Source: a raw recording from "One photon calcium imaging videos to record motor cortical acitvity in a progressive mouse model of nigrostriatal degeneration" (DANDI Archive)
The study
The authors image excitatory neurons of the primary motor cortex (M1) in freely moving MitoPark mice, which progressively lose nigrostriatal dopamine neurons, and in controls, at several ages during a reach-to-grasp task. They ask how cortical activity and skilled movement relate to dopamine decline.

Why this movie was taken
It is one of many repeated sessions, here control mouse ncb1892 at the 18-week age point, and was not selected for its content. Viral CaMKII-GCaMP6f (brighter when calcium rises as a neuron fires) labels excitatory cells, listed as layer 5 intratelencephalic neurons, seen from the side through a prism lens with a head-mounted microscope. Left: fluorescence with out-of-focus glow; any blood vessels look dark. Right: the same field as local dF/F, with a 25 px blur subtracted to remove field-wide changes and each pixel zeroed at its 25th percentile (black -0.7%, white +8.4%); motion or vessel-width changes can also show at vessel edges. The excerpt lasts 59.45 s (171 frames); 7 raw 20 Hz frames are averaged per frame, about 0.35 s, so faster events blur. No motion or bleaching correction was applied here. Reach times and scale are not given; orientation may be rotated or mirrored.

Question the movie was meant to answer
Which cells or regions change in calcium signal during this minute, when, and do any change together?

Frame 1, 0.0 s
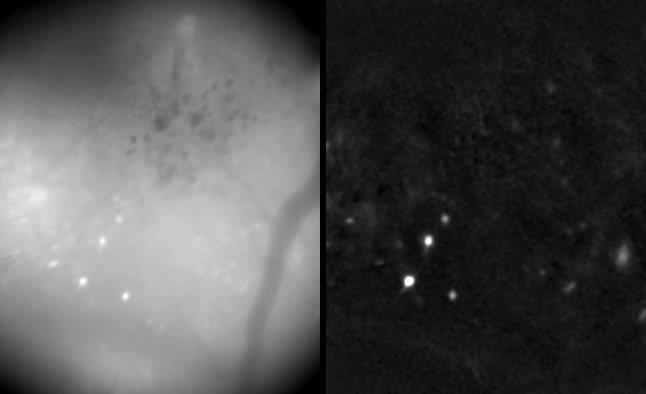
The system is a patch of primary motor cortex in a control mouse, where excitatory cells, listed as layer 5 intratelencephalic neurons, connect cortical areas and project to the striatum. From other work, these neurons help shape skilled forelimb movements, while dopamine tunes corticostriatal circuits and motor learning. As a neuron fires, calcium enters through voltage-gated channels and binds GCaMP6f, which brightens; pumps and exchangers then clear the calcium. The excerpt asks which cells do this, when, and whether any do so together, in an animal without the MitoPark dopamine loss.

A sparse set of neurons already has calcium above its own low level. Two compact cell bodies in one loose group stand out most in dF/F, and the stronger has a short tapering process, probably a proximal dendrite. Two neighbours are moderately raised. One of these, the lowest in the group, is bright in raw fluorescence yet modest in dF/F, so it probably has high resting fluorescence. Weaker, elongated signals flank the large vessel; the broad one could be an out-of-focus cell or a vessel-edge effect. Most tissue is near baseline, though silent, unlabelled and out-of-focus cells look alike here. One frame cannot show whether the active cells rose together.

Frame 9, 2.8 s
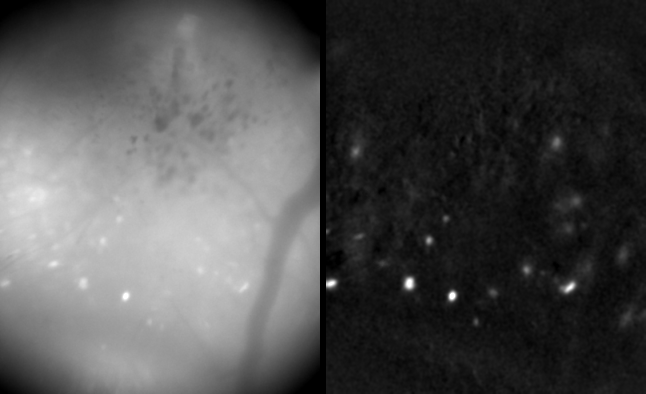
Activity is passing from one set of neurons to another, with different onsets rather than one common burst. Two cells of the original group, including the second brightest, fade steadily, the latter halving in about 2 s. GCaMP6f itself releases calcium far faster (half-time 63 ms in vitro at 37 °C, PMC5138832), so either firing tapers or these cells clear calcium slowly. Their lowest neighbour rises from about 0.3 s and climbs until about 2.1 s, which needs firing over more than a second, then begins to ease. The elongated cell beside the vessel climbs over the same seconds, and a cell at the field's edge follows. By 2.4 s, several weaker, blurrier sources have joined within roughly a second, a possible loose co-activation.

The initially strongest cell dims in raw fluorescence while a second source just below it rises between about 1.4 and 2.1 s, probably an adjacent cell. The broad source across the vessel decays smoothly, favouring an out-of-focus cell over an edge effect. Slight motion may explain the late speckle around the dark spots, but not these opposing changes.

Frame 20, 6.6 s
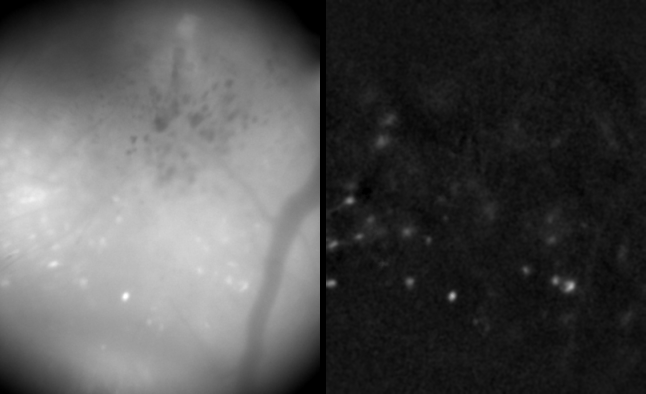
Activity moves into the cluster nearest the bright, hazy tissue, where several small cells rise together between 2.8 and 4.2 s while the earlier leaders decline. At least three neighbours there peak near 4.2 s and fade over the next 2 s, a brief local co-activation that could reflect shared input or recurrent excitation; the movie cannot separate these. A blurrier source beside them, probably an out-of-focus cell, peaks later, around 5.2–5.6 s. By 6.6 s another set has risen: an upper pair, faint at 5.9 s, and two sources near the field's edge with thin tails that may be proximal dendrites.

The two brightest cells and the edge cell decay gradually, faster in the upper of the pair. Slow, smooth tails like these could come from tapering firing or from slow calcium clearance that differs between cells. Its lower neighbour stays bright in raw fluorescence, supporting high resting signal. Beside the vessel, a small second cell joins by 4.2 s, and the elongated signal becomes rounder by 6.6 s, possibly because an overlapping cell takes over. These staggered rises in both directions argue against motion as the main cause.

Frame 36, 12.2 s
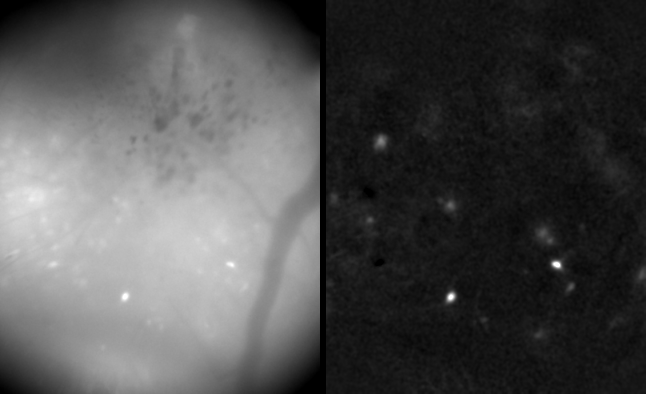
Activity shifts from the hazy-edge cluster to cells nearer the vessel, again in sequence. In the cluster two close neighbours rise together, the lower strongest at 7.7 s and the upper at 8.4 s, then fade by 12.2 s, so their bursts overlap but are offset. A central source emerges by 8.4 s and persists as a dim, blurred cell. The lower cell of the upper pair stays raised throughout while its partner fades by 7.7 s, so those two do not remain coupled.

The lowest bright cell declines until about 10.8 s, then rebounds sharply between 11.2 and 12.2 s, probably as a new burst. A cell next to the vessel starts climbing about a second earlier, by 10.1 s, and reaches a similar brightness, also visible in raw fluorescence; its earlier onset argues against a single shared trigger.

A cluster cell still visible in raw fluorescence turns dark in dF/F by about 8 s. It has decayed after its earlier rise, so it is probably back at rest, below the clip's 25th-percentile zero, rather than abnormally low in calcium. Speckle among the dark spots at 8.4–9.4 s suggests motion, not firing.

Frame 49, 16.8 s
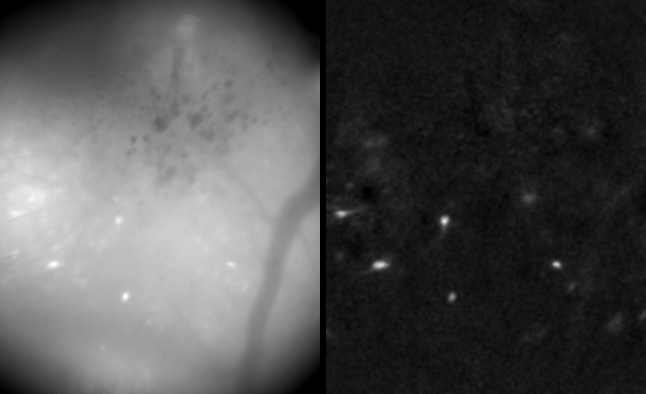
Activity passes back to cells on the hazy side and in the centre, again with staggered onsets. The elongated lower cell of the hazy-side cluster goes from dark in dF/F at 12.9 s to strongly raised by 14.7 s and brightens in raw fluorescence too. So a dark spot here can be a healthy cell sitting at rest, below the level it holds for most of the clip; a second dark spot nearby persists.

A central cell starts rising by 14.7 s and climbs steadily to 16.8 s, its tapering tail probably a proximal dendrite. The blurred source just above it fades, so this is probably a handover between neighbouring cells. At the field's edge, another cell with a thin process brightens sharply between 16.1 and 16.8 s, a faster rise that suggests a fresh burst.

The two cells that were brightest at 12.2 s both decline slowly and smoothly. The one next to the vessel loses nearly half of its rise by 16.8 s and the lower one about a third, so their overlapping activity fades at different rates. The faint vessel-edge streak at 13.6 s is probably motion or a change in vessel width.

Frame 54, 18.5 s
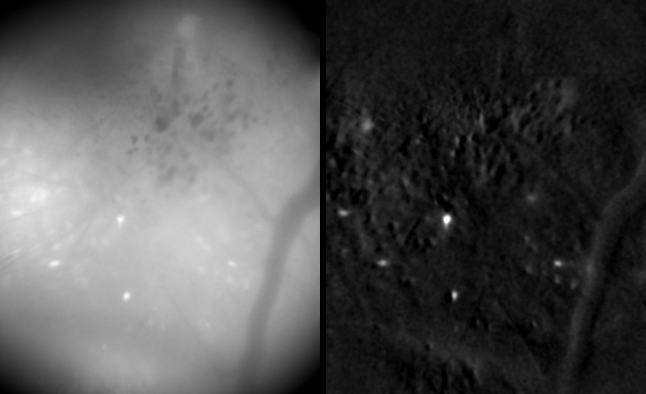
The central cell keeps building calcium while its neighbours wind down, so activity narrows towards one neuron. It has risen since about 14.7 s and is now the brightest in dF/F, and brighter in raw fluorescence too, which suggests sustained firing, with influx still outpacing clearance. The field-edge cell peaks around 17.1–17.5 s and then fades, which fits a short burst. The elongated lower cell of the hazy-side cluster falls steadily from 16.8 s, so these three cells overlap without being locked together.

From 17.5 s the tissue itself probably shifts: the labelled cells and the large vessel move slightly in the same direction, giving paired bright and dark speckle among the dark spots and a bright vessel edge. The mouse may be moving, but no behaviour is shown. The new dark patch above the central cell is therefore probably displacement, not low calcium. The compact spot emerging in the upper hazy-side tissue could be a cell, but the shift makes that uncertain.

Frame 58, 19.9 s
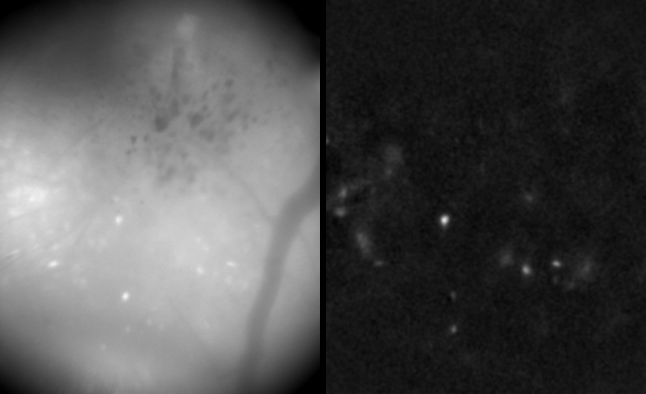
Activity spreads again into several cells once the tissue settles, and the central cell only begins to ease. The speckle, the bright vessel edge and the dark patch above that cell are gone by 19.2 s, supporting displacement for all three. The compact spot in the upper hazy-side tissue outlasts most of the shift and then fades smoothly, so it is probably a cell.

Near the vessel, a cell brightens from 18.9 s in both dF/F and raw fluorescence, and a blurred neighbour joins by 19.6 s. A diffuse source at the vessel edge persists after the shift, favouring an out-of-focus cell there. Over the same second, a broad elongated source strengthens on the hazy side and a small cell rises below the lowest bright cell. This loose overlap could reflect shared input, possibly linked to movement, but the onsets differ.

The elongated hazy-side cell keeps fading. The lowest bright cell nears its baseline yet stays bright in raw fluorescence; displacement probably inflated its earlier dF/F.

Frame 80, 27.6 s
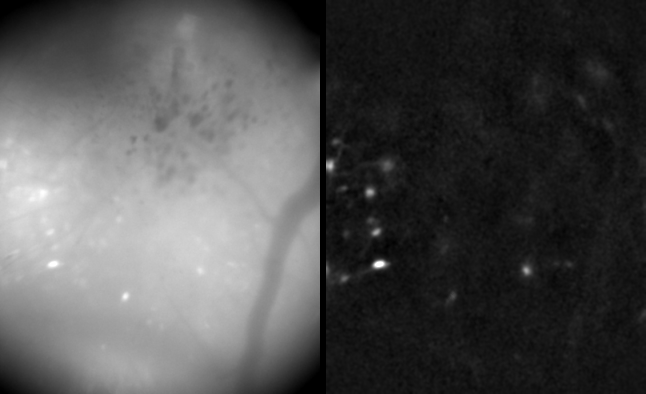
Activity moves back to the hazy-side cluster, where one neuron now holds high calcium while others around it take turns. The elongated lower cell, low at 19.9 s, rises in steps: it peaks near 21.3 s, sags until about 23 s, then climbs again to reach a higher level by 24 s that it keeps to 27.6 s. This points to repeated bursts or continued firing rather than one event; its tapering tail is probably a proximal dendrite. Above it, one cell of a pair climbs gradually from about 21 s and stays raised as its partner fades. A third cell peaks near 25.2 s, then gives way to its immediate lower neighbour. By 27.6 s an edge cell and a blurrier one join together, with thin processes nearby, hinting at brief co-activation.

The central cell fades over about 6 s, and a neighbour that joined it near 22.4 s fades with it. The lowest bright cell drops to its resting level from 22.4 to 26.2 s, then recovers by 27.6 s, just as the cell near the vessel rebounds. That near-coincidence spans distant cells, but one instance cannot establish coupling.

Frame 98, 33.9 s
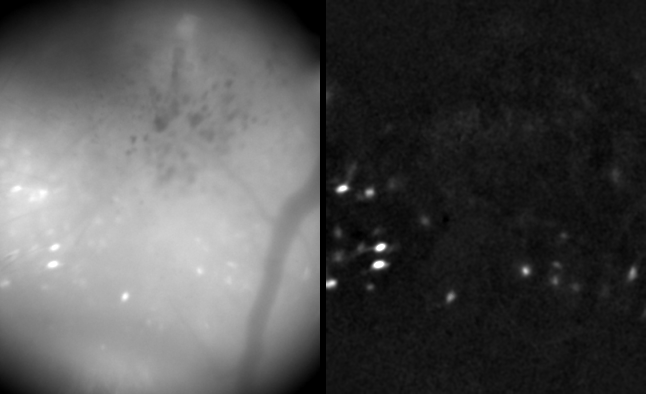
Calcium stays high in one hazy-side neuron while its neighbours turn over, then several cells rise together at the end. The elongated lower cell remains bright throughout, far longer than its own decay would allow, so it probably keeps firing. The cell just above it, with a thin process, gives a small burst at about 28.3 s that fades over 4 s, then climbs steeply from 32.5 to 33.9 s in dF/F and raw fluorescence after the next cell up has declined. Just below the sustained cell, a small cell bursts twice, near 30.1 and 32.2 s. Higher in the cluster, an adjoining cell peaks near 29.4–29.7 s, and another, with a probable dendrite, brightens sharply after 32.9 s. A central cell swells and peaks near 31.8 s.

The edge cell and its blurrier partner both fade by 29.7 s, which supports brief co-activation. The cell near the vessel peaks around 29.7–30.8 s, while the lowest bright cell peaks earlier, sinks until about 33 s and recovers by 33.9 s, so their earlier coincidence does not hold.

Between 32.9 and 33.9 s, small cells beside the vessel and an elongated one across it also rise. Shared input or chance overlap is possible; slight motion near 32.9 s cannot explain all of these compact increases.

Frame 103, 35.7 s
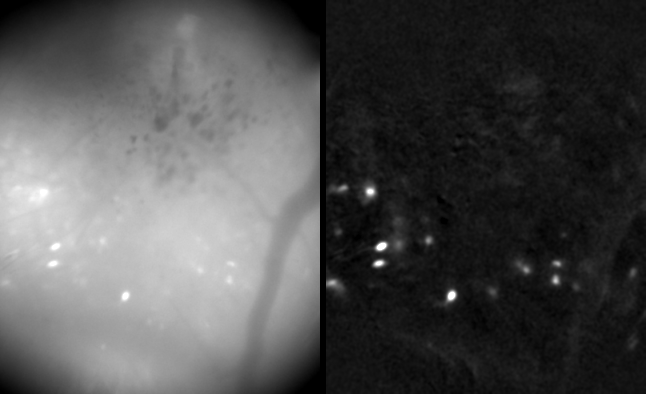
Several cells hand over activity within about two seconds, and the group that rose together at 33.9 s comes apart. The lowest bright cell climbs steeply from 33.9 s in dF/F and raw fluorescence and is still gaining up to 35.7 s, so it probably fires throughout. The cell near the vessel fades over the same seconds as a fainter neighbour joins it, further evidence against fixed coupling between those two.

In the upper hazy-side cluster, the cell with the probable dendrite fades steadily while its neighbour strengthens. Lower down, the sustained elongated cell begins to ease, but the one above stays bright. A blurred, probably out-of-focus cell beside it and a compact cell toward the centre emerge from about 35.0 s, close enough in time for shared input.

Two small cells beside the vessel strengthen together, whereas the elongated cell across it declines. Speckle and a vessel-edge streak near 34.6 s suggest slight tissue motion, but these opposing, persistent changes fit firing better.

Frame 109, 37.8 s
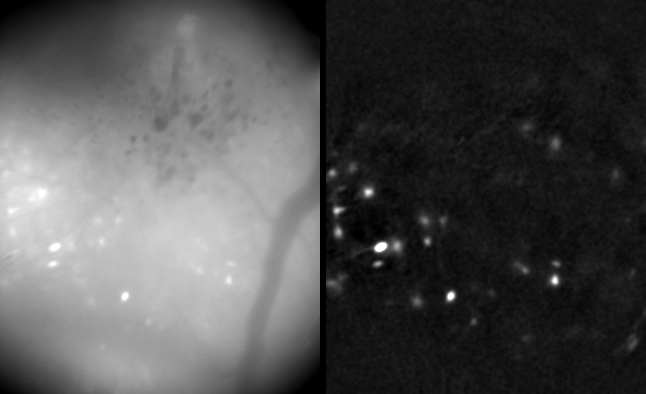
Activity spreads to a wider set of neurons, with more cells raised at once than at any earlier moment, although onsets are spread over about 1.5 s. Two small hazy-side edge cells climb together from 36.7 to 37.8 s, with fainter neighbours above following. Over the same second, a central pair emerges beside the compact cell, whose own calcium eases, and weaker cells appear around the lowest bright cell. Two blurred sources near the dark spots start by 36.4–37.1 s, probably out-of-focus cells. Speckle and the bright vessel edge subside by 37.4–37.8 s while these signals persist, so motion alone does not explain them. Shared input is possible, but independently bursting cells with long calcium tails would also overlap this much at times.

The upper of the two elongated cells dips and then surges to about 37.8 s, probably a second burst, and its thin process, probably a dendrite, becomes clear by 37.4 s, while the lower keeps fading after its long active period. Beside the vessel, the lower small cell strengthens as the upper declines, so that pair's joint rise was temporary. Across it, an elongated source with a thin process brightens near the field's edge.

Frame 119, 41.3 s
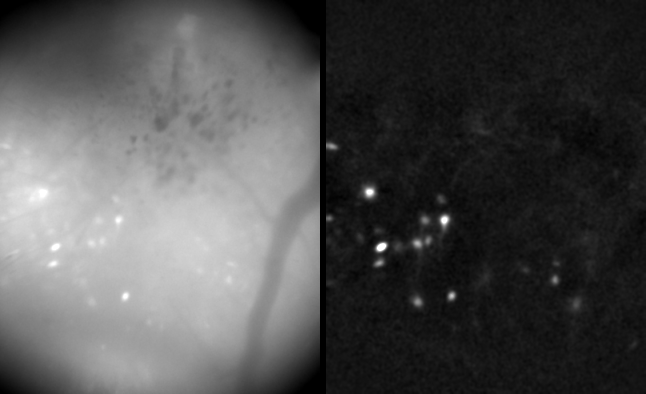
Activity contracts from the broad co-activation at 37.8 s to the central cells, while much of the hazy-side edge group winds down. The central pair separates. Its left cell peaks around 38.5–39.5 s and eases, while the right keeps climbing to 41.3 s in dF/F and raw fluorescence, probably through sustained firing; its downward tail is probably a proximal dendrite. The compact cell below fades, then a close neighbour emerges from 40.2 s and strengthens, and a weaker cell appears above the pair at about the same time. These adjacent, offset rises fit local recurrent or shared input, which cannot be told apart here.

The lower elongated hazy-side cell reverses its decline with a short burst, peaking near 39.2 s, then fades again. Higher on the edge, an elongated cell rises by 38.5 s, peaks near 39.5 s and halves over about 1.5–2 s, like a short burst. The lowest bright cell declines, and its neighbour peaks near 39.5 s. The blurred sources near the dark spots also fade. Tissue shift is strongest at 38.5 s and has settled by 40.2 s, so it cannot explain the central cells' continued rise.

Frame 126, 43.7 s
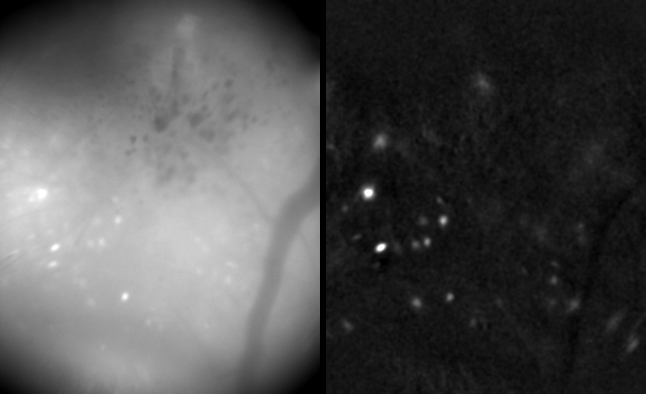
Calcium falls in most of the central cells as a few weaker, more scattered sources take over. The right cell of the central pair, which had been climbing, declines steadily from 41.3 s in dF/F and raw fluorescence, as expected when firing slows. Just below it, the left compact cell fades while its right neighbour peaks near 42.0 s and then eases, another offset handover. The lower elongated hazy-side cell sinks toward its resting level by 43.7 s. The upper one and the round bright cell above it stay high; continued firing is likely, though the round cell's slow decay could carry part of its signal.

Two small edge cells brighten together at 41.6–42.0 s, then part: the upper is gone by 42.7 s, just as the lower peaks and starts to fade. Around 42.0 s, a blurred source beside the vessel also peaks. A hazy-side source, probably an out-of-focus cell, emerges from 41.6 s and persists. From 43.0 s, another blurred source strengthens above the dark spots, as two elongated ones rise across the vessel. The dark vessel border from 42.7 s probably reflects a slight shift or widening, so these late, weak rises are less certain.

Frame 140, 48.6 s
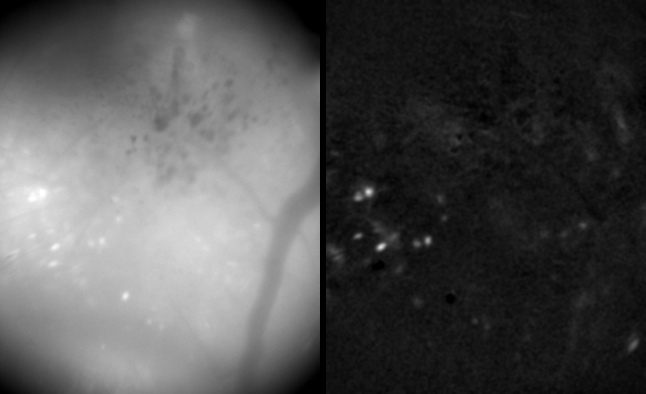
Calcium activity gathers again around the upper elongated hazy-side cell, as longer-active neurons wind down. At the field's edge, a source flares at 44.4–45.5 s and fades. Two sources just above the elongated cell appear by 45.5 s, the right one peaking near 46.2 s before both blur and weaken, and a cell to their left peaks near 47.6 s. The two compact central cells rise within half a second of each other around 45.1–45.5 s, peak at 45.8 and 46.5 s and ease. Earlier they handed over activity, so their timing relation is flexible; shared or local recurrent input could explain this looser grouping.

The upper elongated cell and the round bright cell decline slowly, through tapering firing, slow calcium clearance or both, and a neighbour joins the round cell by 47.9 s. The lower elongated cell and, from 46.9 s, the lowest bright cell return to their resting level and so turn dark in dF/F while staying visible in raw fluorescence. The lowest cell's gradual decline favours reduced firing over the slight motion suggested by speckle at 48.6 s. Across the vessel, the lower elongated source persists as its partner fades.

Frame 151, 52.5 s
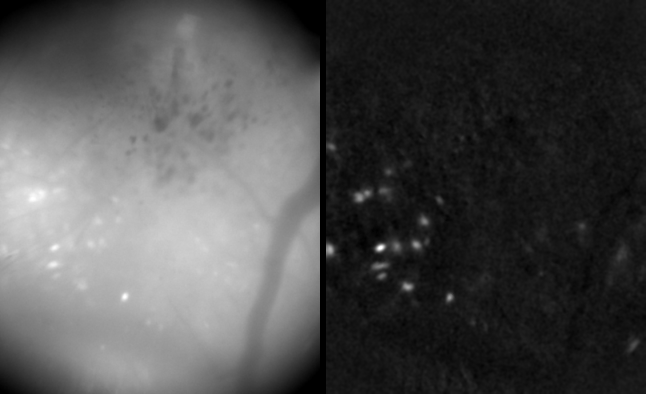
Calcium returns to cells that had gone quiet, and activity builds into another broad, loose co-activation on the hazy side. The lowest bright cell and the lower elongated cell, both at rest and dark in dF/F until 50.4 s, start recovering by about 51.1 s. The lowest cell is bright by 51.8 s and already easing at 52.5 s, whereas the elongated one is still climbing. Both also brighten in raw fluorescence, supporting renewed firing. By 52.5 s a cell just below the elongated one and another nearby have risen, and the upper elongated cell rebounds sharply after a steady decline. Shared input or local recurrent excitation could explain this grouping, but so could chance overlap of independent bursts.

The earlier changes are staggered. An upper edge cell flares by 50.0 s and fades; a lower edge cell stays raised. Of two neighbours toward the centre, the upper peaks near 50.4 s and the lower near 51.8 s. The round cell yields to its left neighbour, and the right compact central cell to its left partner. Tissue motion is strongest at 49.3 s and subsides by 50.4 s, before the main recruitment.

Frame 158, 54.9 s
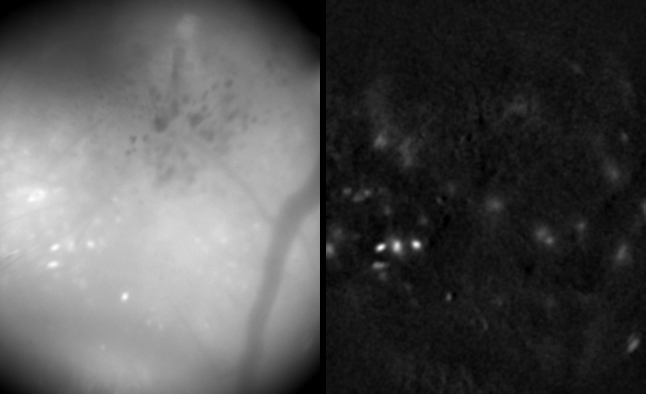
Activity narrows on the hazy side to three neighbouring neurons with high calcium at once, while a second, more diffuse population joins across the field. The upper elongated cell stays high. The farther of the two cells on its central side climbs to a peak around 53.2–53.9 s, then eases slightly, while the one between them is still strengthening at 54.9 s. All three are distinct in raw fluorescence, so this is real but offset co-activation, consistent with shared input or local recurrent excitation.

The other recruits ease at different speeds: the neighbour of the lowest bright cell loses most of its rise by 53.9 s, suggesting a brief burst, while the lowest cell itself sinks slowly with a half-time near 4 s. The lower elongated cell's rebound fades after about 53.2 s.

Blurred sources appear in mid-field and beside the vessel from about 53.2 s, then two broad ones in the upper hazy-side tissue from 53.9 s. Their persistence favours out-of-focus cells or neuropil, though blood-volume changes could contribute. The brief streak near the field's edge beyond the vessel at 53.2 s may be motion. Slight speckle returns late, so a link to movement is possible.

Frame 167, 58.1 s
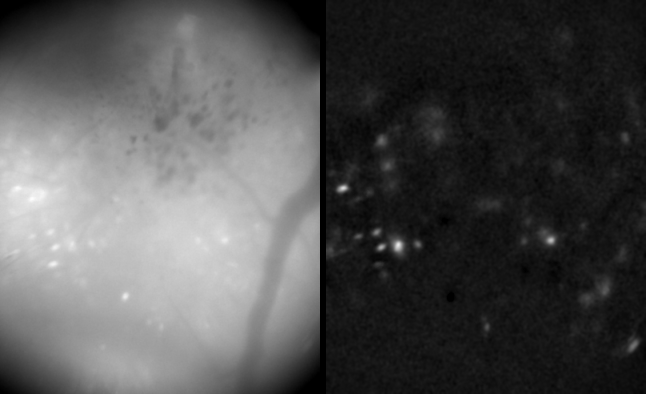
Activity on the hazy side hands over again, with the middle of the three neighbouring neurons keeping high calcium as the others wind down. The middle cell stays the brightest to 58.1 s, probably through sustained firing, while its central-side neighbour drops by 56.0 s and the upper elongated cell eases. The lower elongated cell rebounds briefly around 55.3–56.0 s, together with a small edge cell, and both then fade. A cell above the trio emerges from 56.7 s. Higher on the edge, another brightens sharply between 57.4 and 58.1 s in dF/F and raw fluorescence, consistent with a fresh burst.

The blurred mid-field source and the upper hazy-side ones swell and fade over similar seconds, peaking near 56–57 s. This favours loosely shared activity in out-of-focus cells or neuropil, though blood-volume changes remain possible.

Beside the vessel, a blurred pair gives way to one compact, bright cell, also brighter in raw fluorescence, and two diffuse sources strengthen nearby. The lowest bright cell falls below its usual calcium by 58.1 s, yet stays visible in raw fluorescence.

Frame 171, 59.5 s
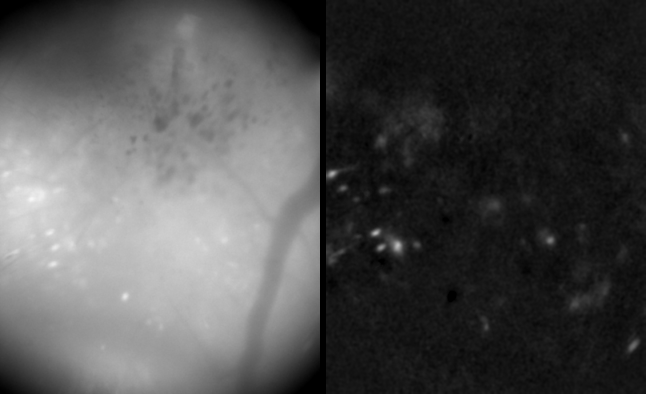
Activity at the hazy-side edge passes to a new cell, while the long-active middle neuron eases. The edge cell that had just burst fades from 58.4 s as its upper neighbour, barely visible then, brightens sharply by 58.8 s, peaks near 59.1 s and also becomes clear in raw fluorescence. A thin process lights up with this cell, so calcium probably rose in its soma and a proximal dendrite together. A small cell toward the centre and a lower edge source with a thin process rise over the same second, suggesting brief local co-activation.

The cell above the trio strengthens until 59.1 s. The compact cell beside the vessel declines, and the lowest bright cell stays near its resting level. The upper hazy-side glow spreads as its compact neighbours fade, which fits neuropil or out-of-focus cells, though blood-volume changes remain possible.

Across the minute, this control M1 patch shows staggered bursts, repeated or sustained firing in a few cells, and loose, changing overlaps that are no tighter than independently timed bursts could give, not one synchronous event or fixed pairing. Without reach times, none can be assigned to movement.

